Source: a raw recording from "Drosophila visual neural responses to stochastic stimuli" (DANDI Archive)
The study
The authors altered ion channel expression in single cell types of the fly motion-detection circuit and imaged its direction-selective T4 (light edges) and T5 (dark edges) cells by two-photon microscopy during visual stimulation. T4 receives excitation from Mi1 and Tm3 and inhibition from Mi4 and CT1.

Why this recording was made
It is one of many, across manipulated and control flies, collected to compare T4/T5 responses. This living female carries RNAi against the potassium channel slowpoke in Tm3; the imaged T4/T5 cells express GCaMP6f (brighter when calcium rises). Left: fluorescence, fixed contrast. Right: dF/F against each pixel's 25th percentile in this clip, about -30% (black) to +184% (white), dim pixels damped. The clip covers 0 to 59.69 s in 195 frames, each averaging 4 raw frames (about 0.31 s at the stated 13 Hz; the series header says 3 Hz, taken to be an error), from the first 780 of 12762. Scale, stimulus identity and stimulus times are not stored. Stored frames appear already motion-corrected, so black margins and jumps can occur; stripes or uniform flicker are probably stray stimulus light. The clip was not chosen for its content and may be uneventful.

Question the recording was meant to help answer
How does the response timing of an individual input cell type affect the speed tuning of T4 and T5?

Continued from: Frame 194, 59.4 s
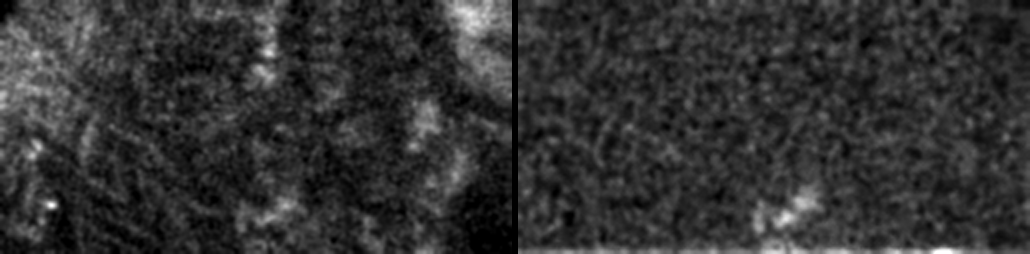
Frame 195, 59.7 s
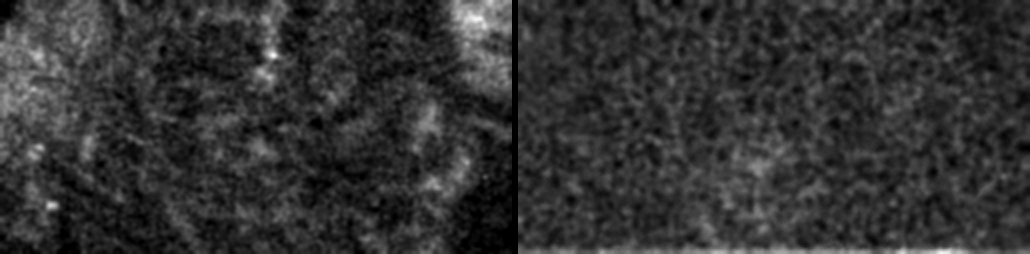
The wave through the T4/T5 array moves on a step, as it did near 11.7 s. The three patches lose nearly all their excess GCaMP6f signal within about 0.3 s, and a weak, diffuse haze with one small patch appears in the adjoining central tissue, deeper in. The haze is faint, but its pattern matches the third step of the earlier sweep, so three successive steps have now repeated in the same order. Neighbouring retinotopic cells recruited by an edge would do this. The fast loss also has a precedent, in the same group at 11.7 s and in the other flies of this series. Fine strands near the dense side tissue blur, so a small focal shift may add to it.

The clip ends there, before the rest of the sweep can be seen. Over the minute, activity crossed the tissue near 11 and 34 s in opposite directions as the screen's probable stray light rose, and more weakly near 23 and 47 s as it fell. That suggests light and dark edges moving each way, with T4 and T5 responding in turn. Edge speeds remain unknown and the responding cells are not matched to a control, so none of this shows how slowpoke loss in Tm3 affects speed tuning.

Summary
T4 and T5 cells detect moving light and dark edges by comparing signals from neighbouring points in space. T4 combines excitation from Mi1 and Tm3 with inhibition from Mi4 and CT1. Slowpoke loss probably alters how Tm3 repolarizes, but Tm3 itself was not imaged.

Most GCaMP6f-labelled neurites stayed near resting calcium, broken by brief waves that were probably visual responses. From 11.1 to 13.8 s, groups brightened in turn from the outer border to the chain of swellings, then in two slender processes. From 33.2 to 35.1 s a wave ran the other way: along the chain from its outer end, into the tissue beyond it, then to the outer border and side cluster. Weaker sequences occurred at 23.1–25.2 s, in the first direction, and at about 46–47.4 s, in the second. At 59.1–59.7 s the first wave's opening steps repeated. A faint uniform glow, probably stray light from the screen, rose near 11, 34 and 59 s and fell near 23 and 47 s. Other flies, controls included, were active at these times and reversed direction between the same bouts. Moving light and dark edges in two opposite directions would explain this.

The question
This movie does not answer it. Speed tuning requires responses to several known edge speeds, compared between knockdown and control flies in matched cells. The glow suggests that T4 responded near 11, 34 and 59 s and T5 near 23 and 47 s, but speed and direction in visual space are unknown. Signals here typically kept about 40% of their peak after 0.31 s, against 45–50% in two control flies and about 30–55% in two other knockdown flies. No slow tail stands out, but averaging over 0.31 s and GCaMP6f kinetics would hide subtler changes. If Tm3 responses are prolonged, T4 might prefer slower edges while T5 changes less, but that is a prediction, not an observation.

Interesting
1. The same neurites lit up in the same order 48 s apart, at 11.1–11.7 and 59.1–59.7 s. I am fairly confident this reflects a repeated stimulus and not drift, because the landmarks stayed sharp and other flies responded at the same times. The stimulus log would settle it.

2. The wave near 34 s ran opposite to the one near 11 s and was strongest in different structures. T4 cells preferring opposite directions may have responded in each, with moderate confidence for the reversal and low confidence for the subtypes. Imaging an identified lobula plate layer with edges of known direction would test this.

3. One neurite stayed raised from about 46.2 to 50 s and faded by 55 s, far longer than the waves. Sustained calcium entry and a fibre drifting into focus both remain possible. Volumetric imaging with a calcium-insensitive red marker would decide; if the signal is real, comparison with control flies could show whether slowpoke loss contributes.

